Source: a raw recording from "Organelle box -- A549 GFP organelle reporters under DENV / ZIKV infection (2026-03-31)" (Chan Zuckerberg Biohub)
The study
Live A549 human lung adenocarcinoma cells, each well carrying one GFP-tagged organelle marker, were imaged in 3D every 6 hours on a spinning-disk confocal under four conditions: two uninfected replicate wells, Dengue virus and Zika virus. The collection lets organelles be compared with and without infection.

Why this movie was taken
It is an uninfected control field, from well B6. Left panel: GFP-tagged RAB11A, a marker for recycling endosomes, shown as the archive's maximum projection, which may not span the cells' whole depth. Right panel: label-free phase of the same field, one plane, reconstructed from brightfield. Four frames, at 0, 6, 12 and 18 h after the first frame; filming began a few hours after virus was added to the infected wells. Scale 0.352 µm per pixel. Fluorescence is reduced in size and shown with gamma 0.7 and fixed contrast, and the brightest parts can saturate. There is no correction for bleaching, drift or focus. Cells can move, divide or detach unseen between frames. The field was not chosen for what it shows and may be uneventful.

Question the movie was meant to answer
How do the RAB11A signal and the cells' number, shape and arrangement look over 18 h without virus, as a baseline for the infected wells?

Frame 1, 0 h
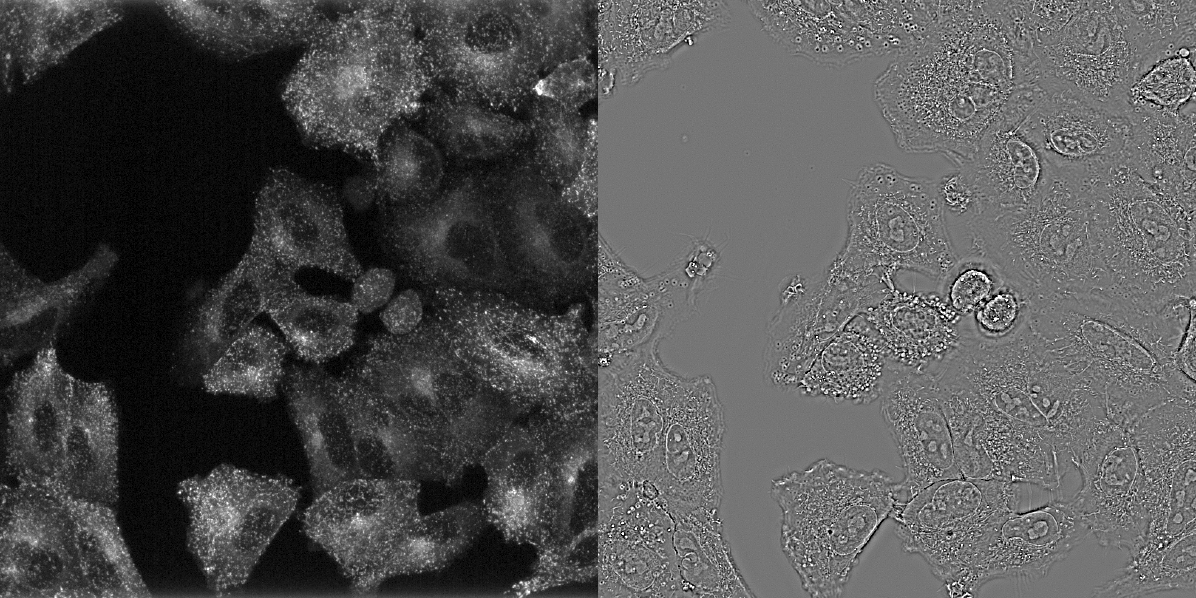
These A549 cells are using RAB11A to return internalised membrane and receptors to the surface. RAB11A is a small GTPase that, in its active state, recruits effectors and motors to recycling endosomes. In other cultured cells these endosomes cluster around the centrosome and send carriers outward along microtubules, supplying membrane for adhesion, migration and cytokinesis. Flaviviruses enter by endocytosis and remodel host membranes, so this uninfected well shows how far the compartment and the cell layer drift on their own.

The cells now form a subconfluent epithelial layer, flat and well spread, with visible nuclei and nucleoli, bordering a large cell-free space. RAB11A marks fine puncta throughout the cytoplasm out to the cell margins, and many cells also have a denser patch beside the nucleus, probably the pericentriolar recycling compartment. Nuclei are largely excluded. Signal differs between neighbours, which could reflect tag expression or cell thickness. One cell at the gap extends a blunt process into it, so some edge cells may be motile.

Two small, round, refractile cells lie side by side in the central group. They are probably daughters of a recent division, although rounding from poor attachment or early death is possible; respreading would favour division.

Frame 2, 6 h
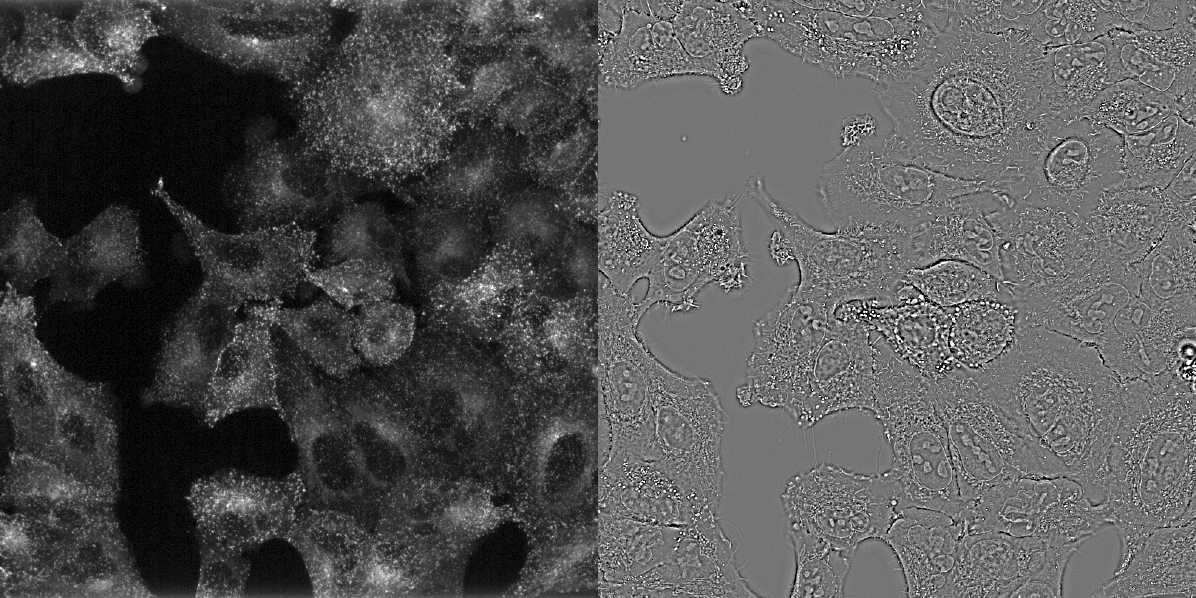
The uninfected layer is closing up, unevenly. Cells crawl into the open space, which falls from about 30% to 20% of the field: sheets at the top and left now reach further in, while the front at the lower left has barely moved. Some small gaps in the central and lower groups have closed, and the lower cell that had only a narrow contact now adjoins its neighbours broadly. More nuclei are visible than at 0 h, so division or arrival from outside is adding cells as well. Smooth concave edges around the remaining holes probably reflect contractile actin pulling between adhesions.

The two round cells are gone, and three compact, still thick cells sit tightly together in their place. One resembles the granular cell already beside the pair at 0 h; the other two could be respreading daughters, which would strengthen the division reading, although six hours is too long to trace each cell with certainty.

RAB11A keeps its pattern of scattered puncta plus juxtanuclear patches, several with a sharp focus, so recycling endosomes are not visibly reorganised across the layer. One edge cell has a long thin process with RAB11A signal at its tip, where fine fibres from a cell of the opposite sheet converge. Endosomes may be supplying membrane at this probable new contact, but the process could equally be a tether or trailing tail under tension. A nearby cell has puncta lining its margin.

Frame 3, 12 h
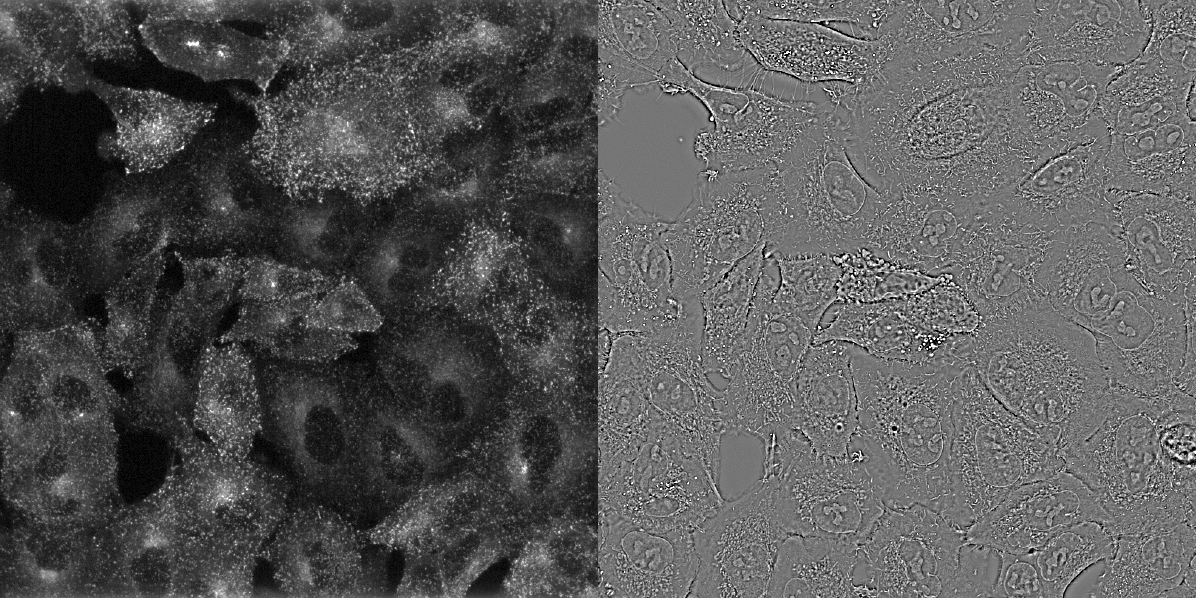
The uninfected cells have nearly completed a continuous layer: fronts from both sides of the space have met, leaving one larger hole at the upper left, a slit beside it and a few small holes, together about 6% of the field. Crawling brought the fronts together, but there are clearly more nuclei than at 0 h, so added cells, by division or arrival from outside, probably account for much of the new cover. The process with RAB11A at its tip is no longer distinct; the cells it lay between now adjoin, which fits the contact suggested at 6 h.

An elongated, thick cell at the top has two intense RAB11A foci about 10 µm apart. It shows no clear nuclear outline and no RAB11A-poor nuclear shadow, unlike its flat neighbours, and fine fibres span the slit along its margin, probably retraction fibres left as its edge withdrew. Early mitosis, with recycling endosomes at separated centrosomes, would explain all three; human recycling endosomes carry centrosome proteins in metaphase [PMC8933627]. A contracting interphase cell with two endosome clusters remains possible, since neither DNA nor centrosomes are labelled.

Elsewhere RAB11A still marks dispersed puncta and juxtanuclear patches, some with a single sharp focus as before, so such foci alone should not be taken as an infection effect.

The compact central cells have become longer and more angular but stay thicker than their neighbours. A refractile body about 15 µm wide at the right edge has no RAB11A outline of its own, so it is more likely a dead cell or debris on the layer than a dividing cell.

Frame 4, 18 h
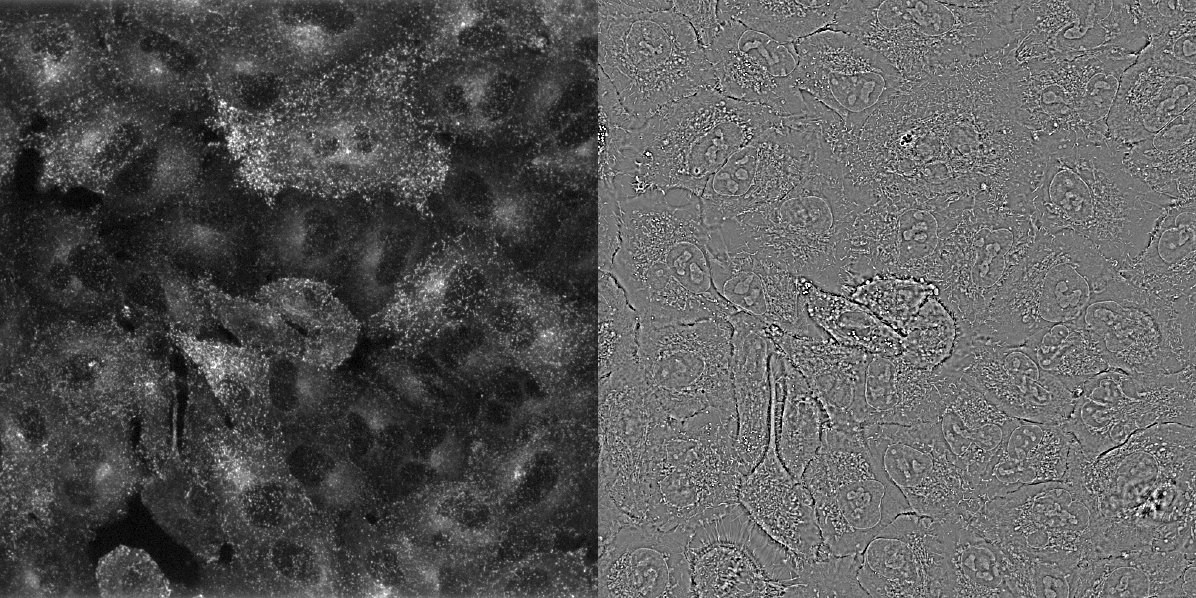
The uninfected cells have now almost sealed the layer: cells from several sides have advanced into the large upper-left hole, leaving only narrow slits, and under 3% of the field is bare. About 50 nuclei are visible, against about 35 at 0 h, a rise close to the gain in covered area. Added cells, by division or arrival from outside, therefore probably supplied most of the cover, with crawling distributing them, rather than each cell spreading wider.

The layer is still not static. Near the lower left the 12 h hole has closed, but a new opening of similar size, about 420 µm², has appeared just below it on ground that cells covered at 12 h. Fine fibres radiate across it from a compact cell, probably retraction fibres left as that cell pulled inward; detachment or early mitotic rounding could both do this, since both leave such fibres [PMC10165398]. A second cell bordering the opening draws out a thin process about 35 µm long between neighbours, perhaps a trailing tail.

The central cells remain thick and tightly grouped, so they have not fully flattened. A refractile mass, still without matching RAB11A signal, now overlies a flat cell near the right edge; it may be the body seen there at 12 h, carried or fallen onto the layer.

RAB11A remains in puncta and juxtanuclear patches. The paired foci are no longer seen, and two ordinary nucleated cells lie near that place, which fits completed division without proving it. Single sharp foci persist in other cells. In the large bright cell, puncta concentrate along one margin, possibly peripheral recycling or simply local thickness. Controls therefore vary this much without virus.

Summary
These uninfected A549 cells use RAB11A recycling endosomes to return internalised membrane and receptors to the surface; in other cells, this traffic also supports adhesion, migration and cytokinesis. At 0 h, flat cells bordered a large open space, with RAB11A in dispersed puncta and, in many cells, a juxtanuclear patch, probably the pericentriolar recycling compartment. By 6 h sheets had advanced unevenly, a RAB11A-tipped process met fibres from the opposite sheet, and the two round central cells had been replaced by compact ones, consistent with daughters respreading. By 12 h the fronts had met except around a few holes, and one thick cell with paired RAB11A foci and probable retraction fibres was a candidate for early mitosis. By 18 h narrow slits remained, while a new opening had formed at the lower left on ground covered at 12 h, beside a compact cell with probable retraction fibres. Nuclei rose roughly in step with covered area, so added cells, by division or immigration, probably supplied most of the cover, with crawling distributing them. RAB11A kept its overall pattern throughout.

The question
The movie answers this partly. All four frames show RAB11A as puncta plus juxtanuclear patches, without layer-wide collapse, dispersal or loss. Brightness differs strongly between neighbours; single sharp juxtanuclear foci occur in every frame, while the intense pair is seen only at 12 h. Open space falls from about 30% of the field (0 h) to 20% (6 h), 6% (12 h) and under 3% (18 h). Nuclei counted by eye rise from about 35 to 50, so mean area per nucleus changes little; division cannot be separated from immigration. Most cells stay flat, while a central group stays thick, and closure can reverse locally. One field, six-hour gaps, possible focus change and saturation prevent a quantitative baseline. Infected wells should therefore be compared at matched density and time, using several fields.

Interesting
1. The large RAB11A-bright cell in the upper centre shows two unequal nuclei at 0 h. At 6 and 12 h a large oval with several rounded bodies inside occupies its centre without excluding RAB11A, and at 18 h two RAB11A-poor holes flank a bright focus. It is probably multinucleate, perhaps after failed cytokinesis or fusion, rather than having one giant nucleus. Confidence is moderate for more than one nucleus and low for the cause. DNA and membrane staining with frequent imaging would test it.

2. One elongated cell at 12 h has two intense RAB11A foci about 10 µm apart, no visible nucleus or RAB11A-poor nuclear shadow, and probable retraction fibres. Recycling endosomes may be gathering at separated centrosomes in early mitosis. However, rounded, possibly mitotic cells in other control fields do not show such a pair, so other membrane clusters are possible. Confidence is low to moderate. Pericentrin or gamma-tubulin and DNA co-labelling, with imaging every few minutes, would show whether the foci mark centrosomes and precede division.

3. Compact central cells rearrange yet stay thick from 6 to 18 h, and thick granular cells already lay there at 0 h, so respreading daughters cannot explain the whole group. Crowding, weak substrate adhesion or a distinct clone could. Confidence is high that a thick group persists, moderate that it is the same cells, and low for the cause. Lineage tracking, paxillin staining and traction measurements would distinguish these.

